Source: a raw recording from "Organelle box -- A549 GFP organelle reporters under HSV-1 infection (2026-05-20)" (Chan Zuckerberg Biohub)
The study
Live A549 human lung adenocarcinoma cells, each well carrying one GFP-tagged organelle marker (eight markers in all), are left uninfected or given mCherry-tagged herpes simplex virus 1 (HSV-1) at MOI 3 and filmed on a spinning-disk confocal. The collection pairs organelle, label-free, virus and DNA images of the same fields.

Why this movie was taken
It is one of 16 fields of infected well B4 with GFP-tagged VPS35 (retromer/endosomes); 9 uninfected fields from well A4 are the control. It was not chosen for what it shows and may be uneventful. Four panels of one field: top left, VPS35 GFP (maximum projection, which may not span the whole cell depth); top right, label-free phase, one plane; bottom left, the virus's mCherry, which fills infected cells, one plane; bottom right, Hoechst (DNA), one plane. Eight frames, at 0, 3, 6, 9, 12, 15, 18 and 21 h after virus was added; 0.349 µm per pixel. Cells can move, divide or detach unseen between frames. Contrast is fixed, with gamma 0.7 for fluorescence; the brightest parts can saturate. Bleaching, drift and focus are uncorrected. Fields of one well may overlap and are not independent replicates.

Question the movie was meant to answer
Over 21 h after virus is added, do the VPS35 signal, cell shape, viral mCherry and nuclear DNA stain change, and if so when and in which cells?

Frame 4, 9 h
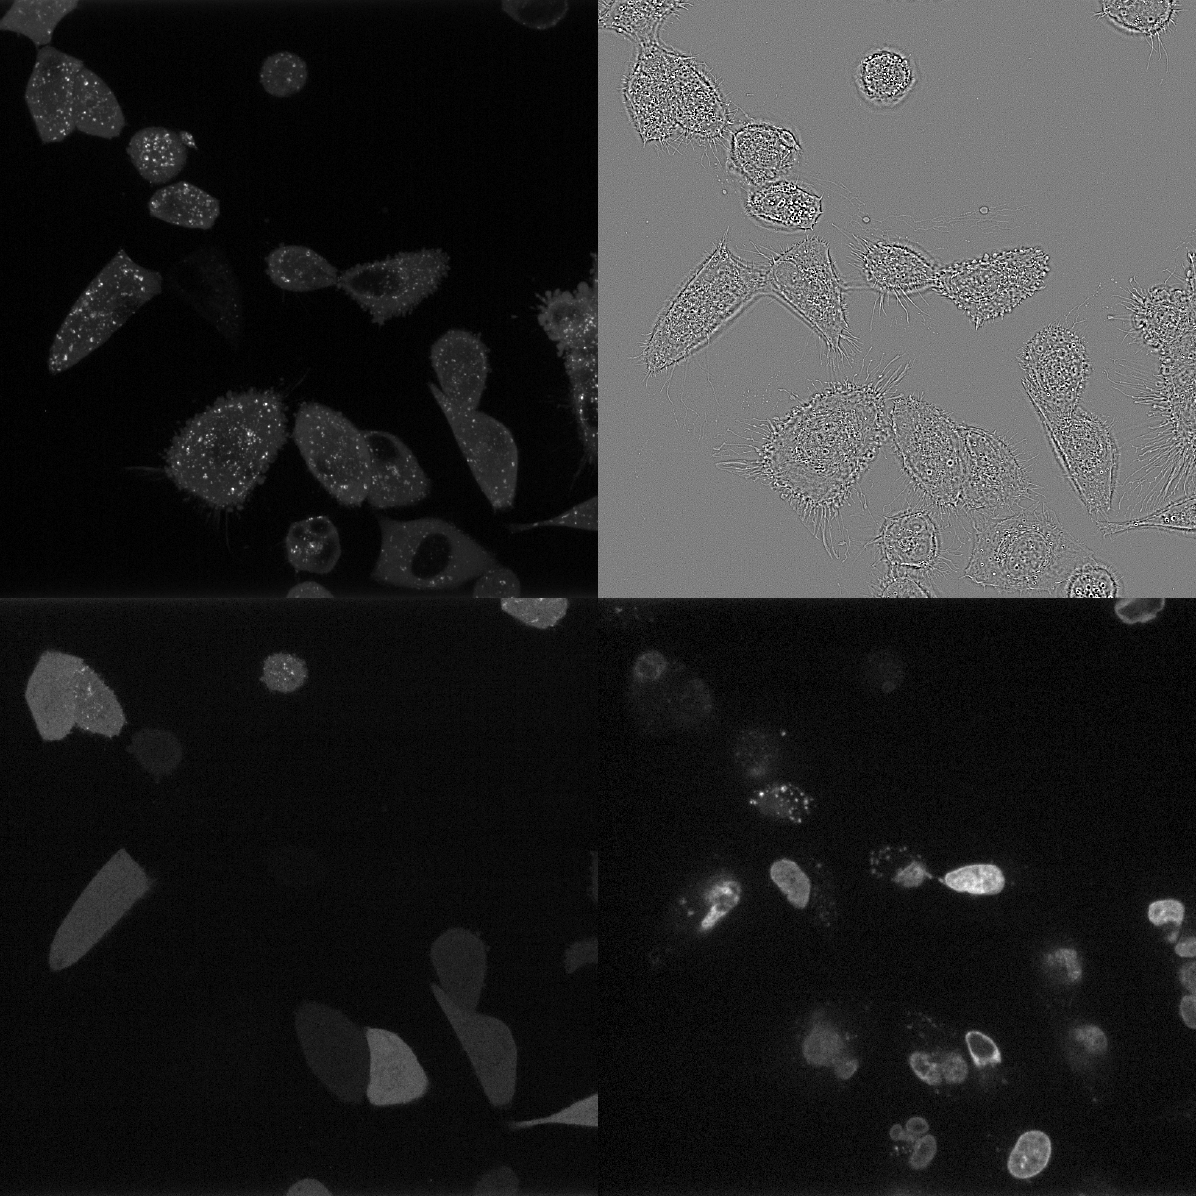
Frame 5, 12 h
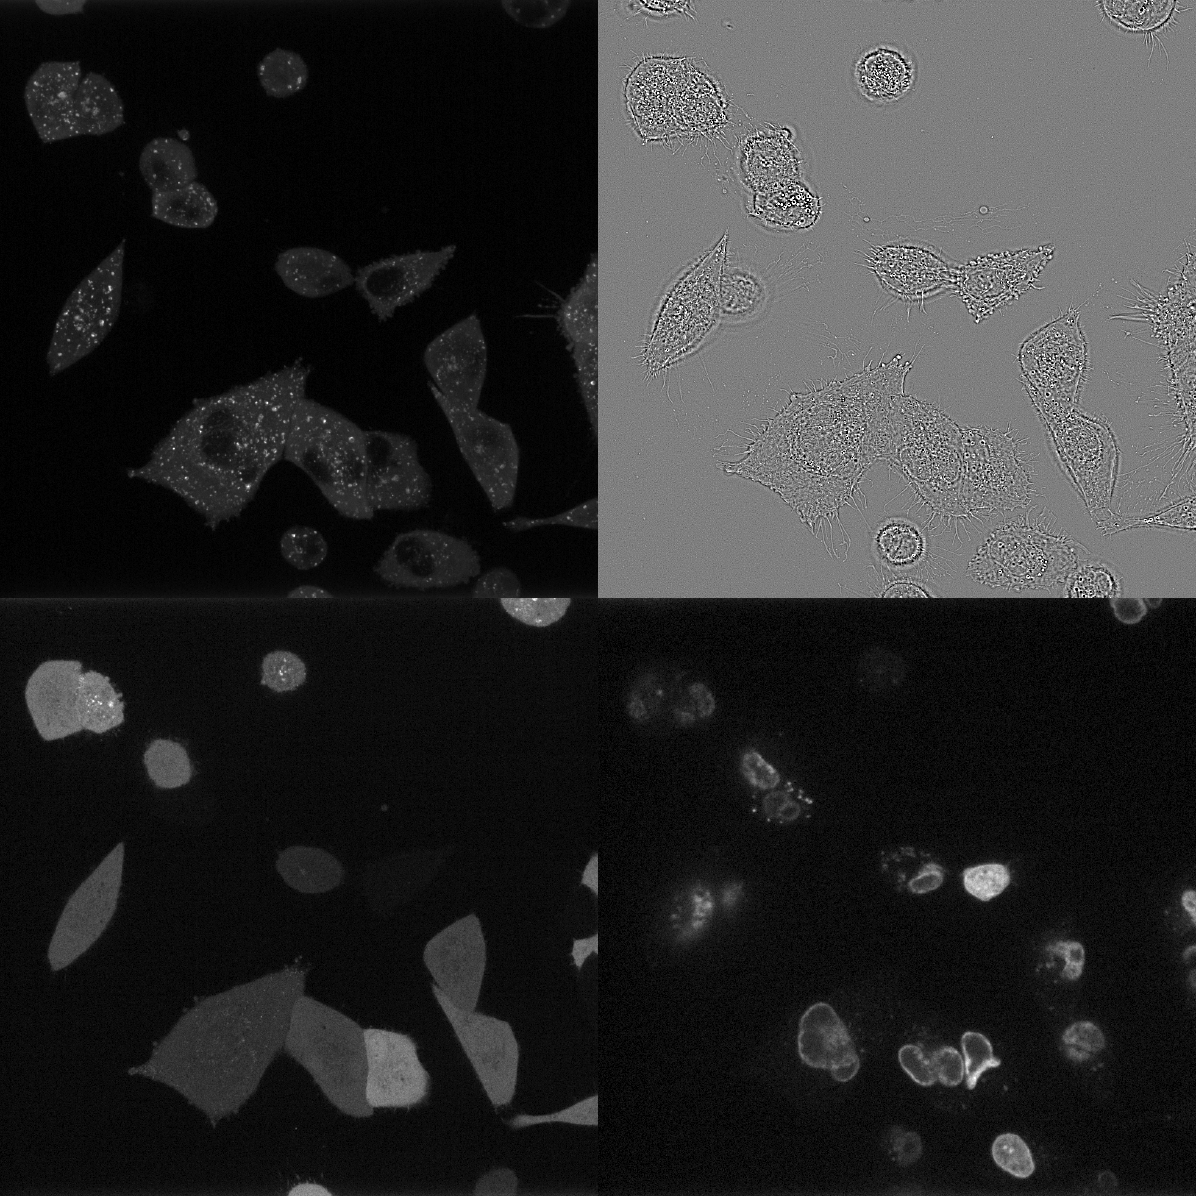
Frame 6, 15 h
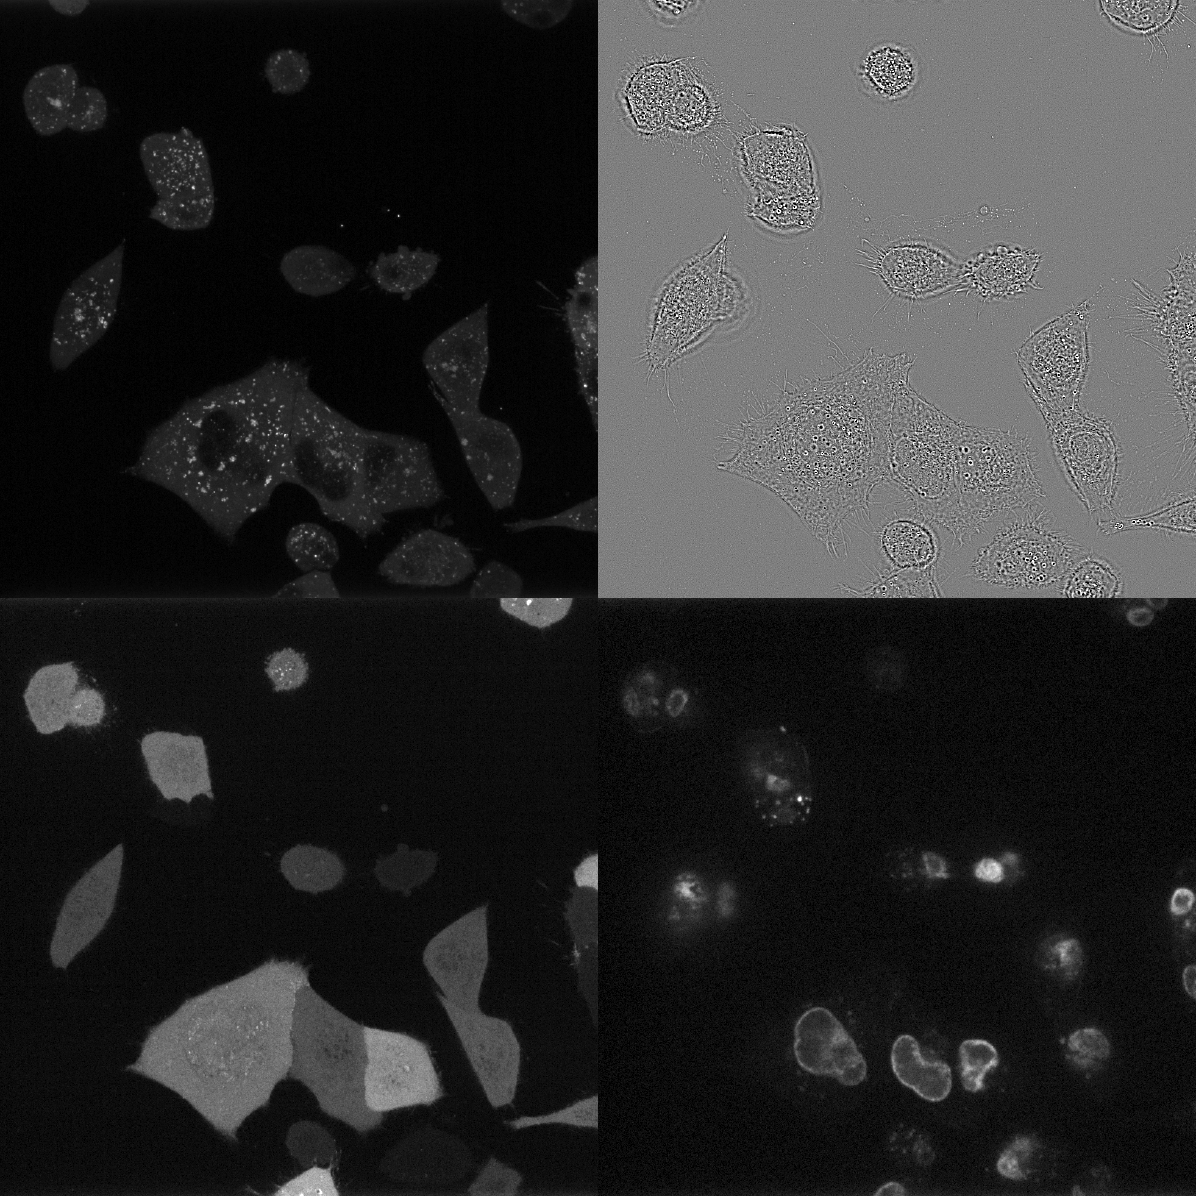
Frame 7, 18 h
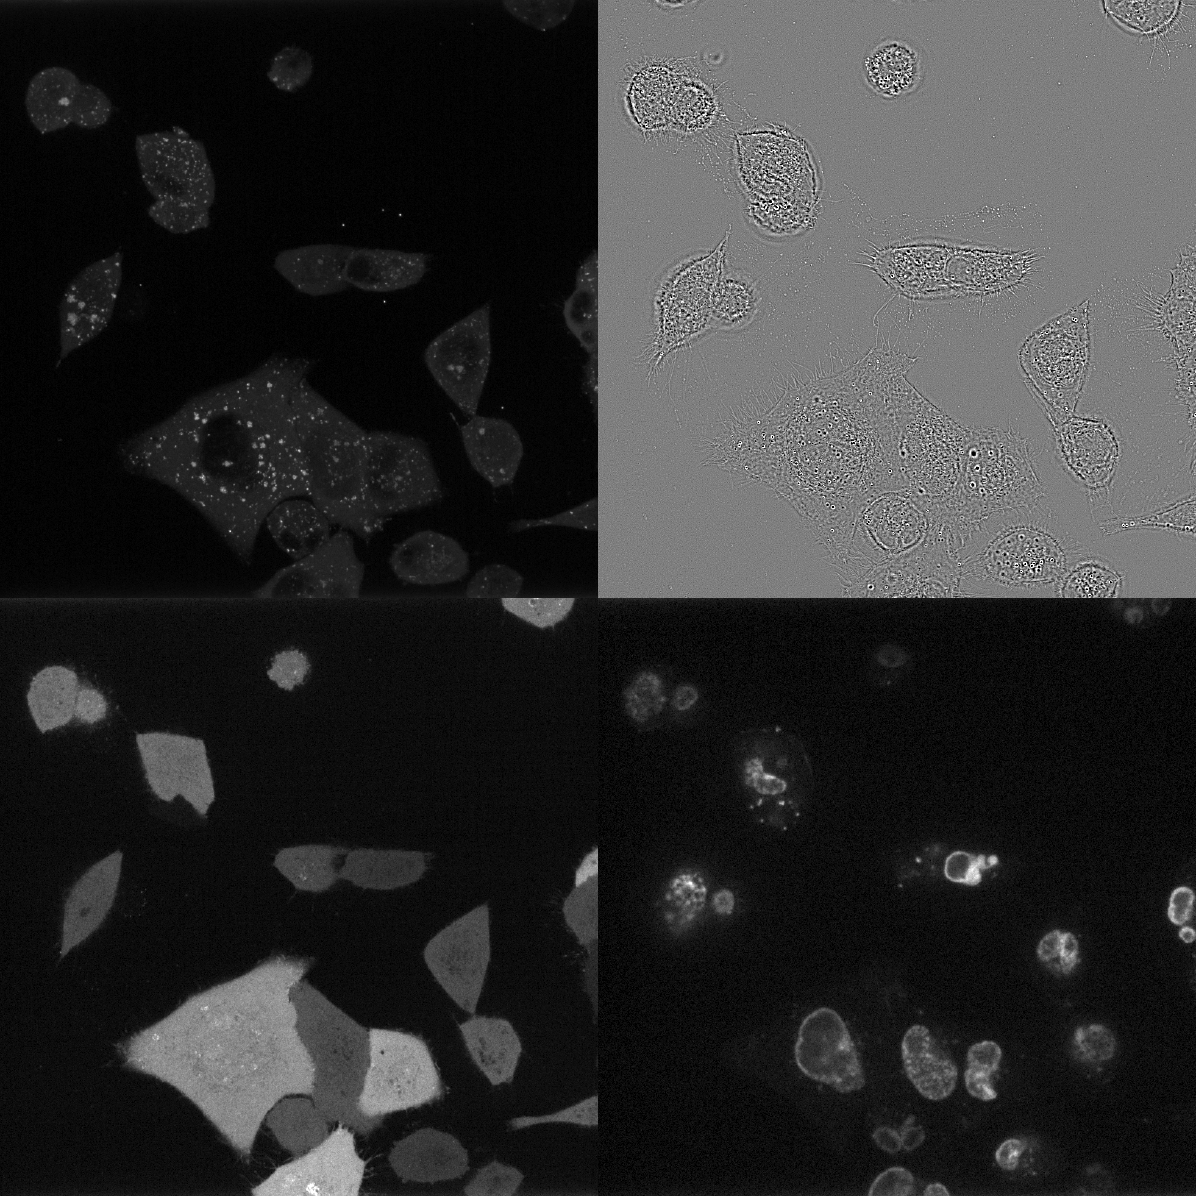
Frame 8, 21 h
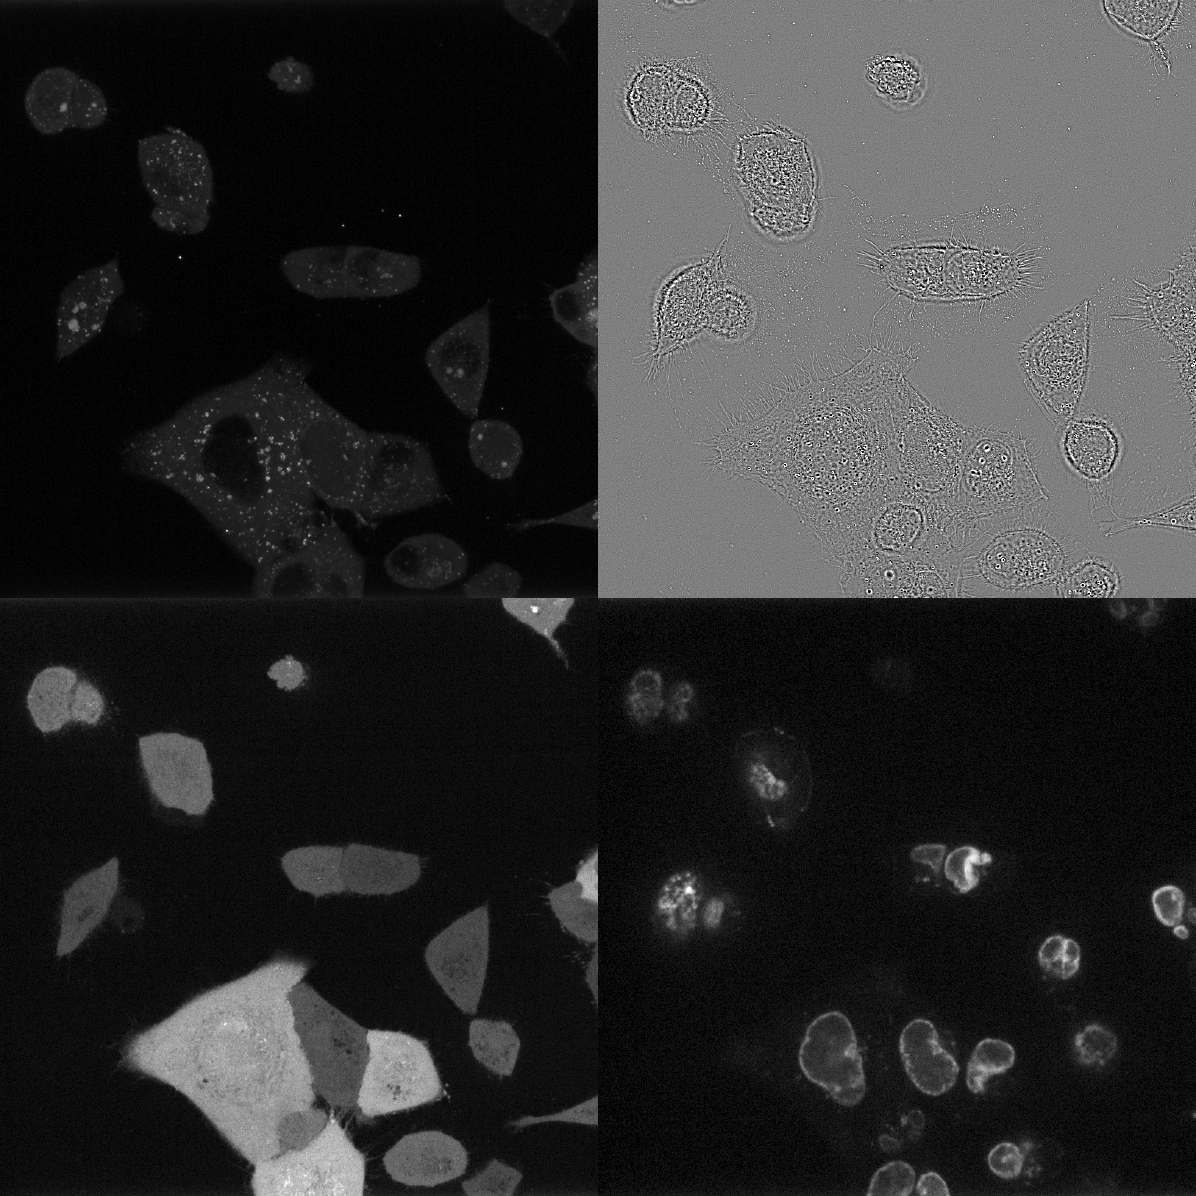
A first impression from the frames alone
The later-starting cell makes the most reporter while an earlier neighbour stays dim. Seen: the dim neighbour is already faintly positive at 9 h, when the large cell is dark. By 15 h the large cell has overtaken it after a roughly 3.5-fold rise in 3 h, and the neighbour stays dim between two bright cells to 21 h, with sharp borders. Its nucleus is nonetheless hollow and rimmed. Inference: the rate of viral output is set separately from onset and from chromatin displacement, perhaps by genome number, host biosynthetic capacity, cell size or a partial antiviral state. Cell height in a single optical plane may contribute, but the large cell is flat and should not gain from thickness.

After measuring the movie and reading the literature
Late-starting infected cells can still become brightest
In cells infected with a red-glowing herpes virus, one cell that lit up later than its neighbour ended about three times brighter, a real difference between cells that earlier herpes studies already describe in general terms.

First, what is missing or went against the reading. No z-stack of mCherry, genome count or antiviral marker exists, so no cause can be tested. Output is not cleanly separate from onset: among 53 hand-tracked cells in four fields of one well, later onset goes with lower final brightness (within-field -0.34, p 0.017). In 106 of 168 pairs with onsets at least 2 h apart, the later cell did not end brighter. Yet the pair test lies within shuffled expectation, and neither slope (p 0.11) nor brightness 9 h after onset (p 0.075) is clearly tied to onset. The honest reading is a loose link, part of which may simply be less time to accumulate reporter.

The event itself is real. The neighbour is at 7.3 units at 9 h when the large cell is at noise (0.7); they are close at 12 h (26 and 21); by 21 h the large cell is three times brighter (129 against 42). Saturation is negligible. mCherry and Hoechst are single planes, so cell height could have mattered, but the ratio is about the same inside both nuclei (127 against 45) and diffuse GFP is equal. GFP is a projection and weak evidence on height. Frames 3 h apart blur onset times, but not the 9 h difference. Per area the large cell only equals the end cell, and another cell in the field is brighter.

Crossings over 2x occur in 18 of 168 pairs, in all four infected fields, from a handful of late cells. Two of two uninfected fields opened show no mCherry.

The reader also said chromatin displacement is separate from output. A rim-to-core Hoechst score at 21 h is 1.78 in the dim cell and 1.75 in the large one. Across 46 nuclei it is unrelated to mCherry (rho 0.13, p 0.37), and 6 of 14 hollow nuclei are dim. The score is noisy in one plane, so this is suggestive only. Area is unrelated to brightness, and 6 h GFP relates negatively, so simple size or capacity explanations gain no support.

Ordinary cell-to-cell variation in viral expression is the best explanation; genome number, host state or, in some late cells, infection by neighbours' progeny are inferred candidates.

The principle is in print: PMC5671993 says onset is not always indicative of level although the two correlate; PMC5161387 ties level to genome number and finds a minority switching rank. The record has no paper. What remains is an illustration in A549 cells with nuclei imaged alongside.

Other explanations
1. Optical artefact (single plane, height, focus), about 5%. Against: same L/D difference inside both nuclei, sharp borders, equal diffuse GFP. Decisive test (mCherry z-stack) cannot be run.
2. Cell size sets concentration, about 10%. Against: area against 21 h mCherry rho 0.05, n 50, though some areas are merged cells. Size adds to L's total.
3. Host capacity. GFP at 6 h relates negatively to final mCherry (rho -0.35, p 0.010, n 53), the opposite of the simple prediction; at 6 h infection may already lower GFP, so this is a poor proxy. Not excluded.
4. Number of genomes starting replication, about 45% as main contributor: consistent with PMC5161387; no FISH, not testable here.
5. Secondary infection by progeny from neighbours giving late, steep cells, about 15%. L is hollow already at 12 h, against it for L; not excluded for j and n of B_4_11.
6. Partial antiviral state in D, about 15%. No marker; D still has a replication-type nucleus. Not testable.

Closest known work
Nearest: PMC5671993 (passages opened): mCherry HSV-1 at MOI 5; onset varies by more than 3 h; 'while the onset of expression is not always indicative of the levels of expression, there is a correlation between the two parameters (Supplementary Figure 3)'. Same finding. Differs: CMV-driven nuclear reporter, first 10 h. That supplementary figure probably plots it; not seen.
PMC5161387 (passages opened): mCherry HSV-1 level tracks number of genomes replicating; ranks mostly kept, under 10% switch extreme groups at MOI 100, less clear at MOI 10. Differs in MOI and cells.
PMC6570482 (passages opened): timing and rate of HSV-1 expression both vary between fibroblasts at MOI 2.
PMC10901367 (passages opened): early-reporter timing weakly predicts late-reporter timing (R2 0.22-0.23). Timing, not level.
PMC12153267 (passages opened): heterogeneous late protein, threshold for progeny.
PMC8100109 (passages opened): poliovirus slope, maximum and midpoint distributions.
PMC5473834, PMC6832731 (search abstracts only): HSV-1 chromatin margination.
Left as new: only the pairing of 21 h reporter level with Hoechst hollowing in A549 cells, with a weak null.

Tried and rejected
Automatic watershed tracking merges touching cells and splits granular ones, so hand-placed points were used; the list is of followable cells, not exhaustive, and may favour some behaviours. Area effect and positive initial-GFP effect: not found. Earlier wording that full independence was rejected is narrowed: it holds for final brightness by rank correlation (p 0.017 within field) but not by the pair test, slope or age-matched level. Rim/core scoring has one visible positive (L, D) and a control, but misses some nuclei.

